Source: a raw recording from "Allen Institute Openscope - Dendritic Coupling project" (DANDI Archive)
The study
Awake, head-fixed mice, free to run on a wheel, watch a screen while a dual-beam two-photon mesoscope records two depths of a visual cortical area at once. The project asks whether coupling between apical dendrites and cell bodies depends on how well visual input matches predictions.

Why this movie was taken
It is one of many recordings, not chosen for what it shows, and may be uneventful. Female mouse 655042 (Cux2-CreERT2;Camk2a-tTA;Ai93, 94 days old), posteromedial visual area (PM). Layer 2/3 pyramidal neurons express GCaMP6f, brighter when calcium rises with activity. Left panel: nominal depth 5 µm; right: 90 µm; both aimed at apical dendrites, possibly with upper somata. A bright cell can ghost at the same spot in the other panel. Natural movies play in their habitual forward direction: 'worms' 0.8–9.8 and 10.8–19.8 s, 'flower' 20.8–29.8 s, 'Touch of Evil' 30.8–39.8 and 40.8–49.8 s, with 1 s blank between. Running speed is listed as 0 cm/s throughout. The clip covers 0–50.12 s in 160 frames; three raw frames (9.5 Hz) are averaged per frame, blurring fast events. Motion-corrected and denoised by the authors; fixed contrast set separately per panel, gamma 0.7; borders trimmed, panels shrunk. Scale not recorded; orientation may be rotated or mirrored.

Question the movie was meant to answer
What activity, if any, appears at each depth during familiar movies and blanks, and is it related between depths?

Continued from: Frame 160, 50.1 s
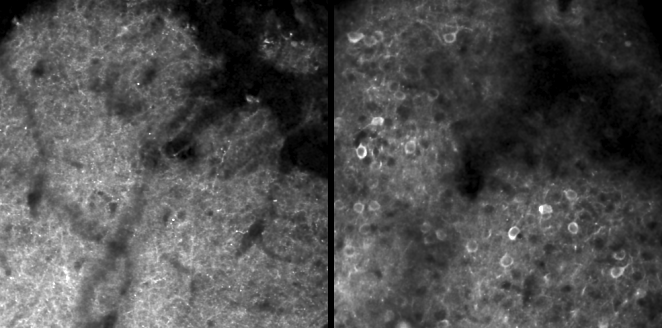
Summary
Layer 2/3 pyramidal neurons of area PM collect feedback in layer 1 tufts and integrate it with other input at deeper somata. Calcium entering during spikes or dendritic events brightens GCaMP6f, then is cleared. Visible activity was sparse throughout, with no somatic population response at any movie onset, while several bright somata stayed steady. In this mouse line single spikes are mostly missed under population imaging [PMC8060029], so sparse here means few bursts.

One ring-shaped soma was clearing calcium at 0–1.6 s and fired again near 10.1, 13.6, 20.2 and 49.8 s. A second ring, beside a pointed body, fired once, at 32.5–32.8 s. The pointed body and a small body with fine dendrites rose together at 2.2, 4.7, 14.2 and 20.5 s; the pointed body was strongly active from 15.8 to about 18.9 s with little from the other, which fired without it at 24.6 s. During 'Touch of Evil', a compact cell and a vessel-edge cell were co-active at 32.8, 35.3 and 42.6 s; the compact cell alone was clear at 38.5 (weakly) and 45.4 s. A lobed patch lit at 8.2, 18.3 and 48.2 s, and an elongated body at 24.6, 26.8, 36.6 and 46.6 s.

Layer 1 branches lit in large events at 16.7, 17.7, 29.9–31.2 and 40.3–40.7 s.

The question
The movie answers this partly. Activity is clear at each depth: somatic and dendritic transients in the deeper plane, and brief branch and puncta events in layer 1, during movies and around blanks (10.4, 20.5, 29.9 and 40.3 s). Blanks are too short, relative to calcium decay and frame averaging, to compare with movies.

The depths are related for some structures. The beaded layer 1 process rose and fell with the small top body at 4.7, 14.2 and 24.6 s. Branches beside the vessel lit with a faint deeper body at 6.6, 16.7, 26.5–26.8 and 46.6 s. A set of layer 1 branches lit with a spot at the deeper plane's edge at 29.9–30.9 and 40.3 s. These fit soma or trunk and tuft of single neurons, and in motor cortex most layer 2/3 dendritic transients coincide with whole-cell events [PMC6821494], but no connection is visible. Most other somatic bursts, including those of the ring-shaped somata and the compact cell, had no convincing tuft partner. With only forward movies, the effect of prediction cannot be tested.

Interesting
First, cells tended to repeat at the same time into a movie. The lobed patch fired 7.4–7.5 s into both 'worms' showings and the second 'Touch of Evil'; the elongated body fired 5.8–6.0 s into 'flower' and both 'Touch of Evil' showings. Such 10 s repeats were about three times commoner than expected by chance in both planes. Mouse visual cortex is known for sparse, well-timed firing episodes to a repeated movie [PMC8397750], but here matches also crossed different movies, so shared timing or structure may matter as well as content. Confidence is moderate. Many repeats with shuffled movie order and blank lengths would test it.

Second, co-active partners were only loosely coupled: the pointed and small bodies separated and rejoined, and the vessel-edge cell rose at most faintly at 45.4 s. This may reflect partly shared input with different thresholds. I am fairly sure of the separation, much less of its cause. Longer recordings could compare their correlations during movies and darkness.

Third, layer 1 branches lit together without a resolved soma (40.3 s), or dimmed out of step (18.0 s). This could mean branch-specific dendritic events, or back-propagating spikes from unseen parents. Confidence in local events is low. Sparse labelling, volumetric tracing and faster imaging of one neuron's soma and tuft could separate these, with NMDA-receptor block testing dendritic spikes.

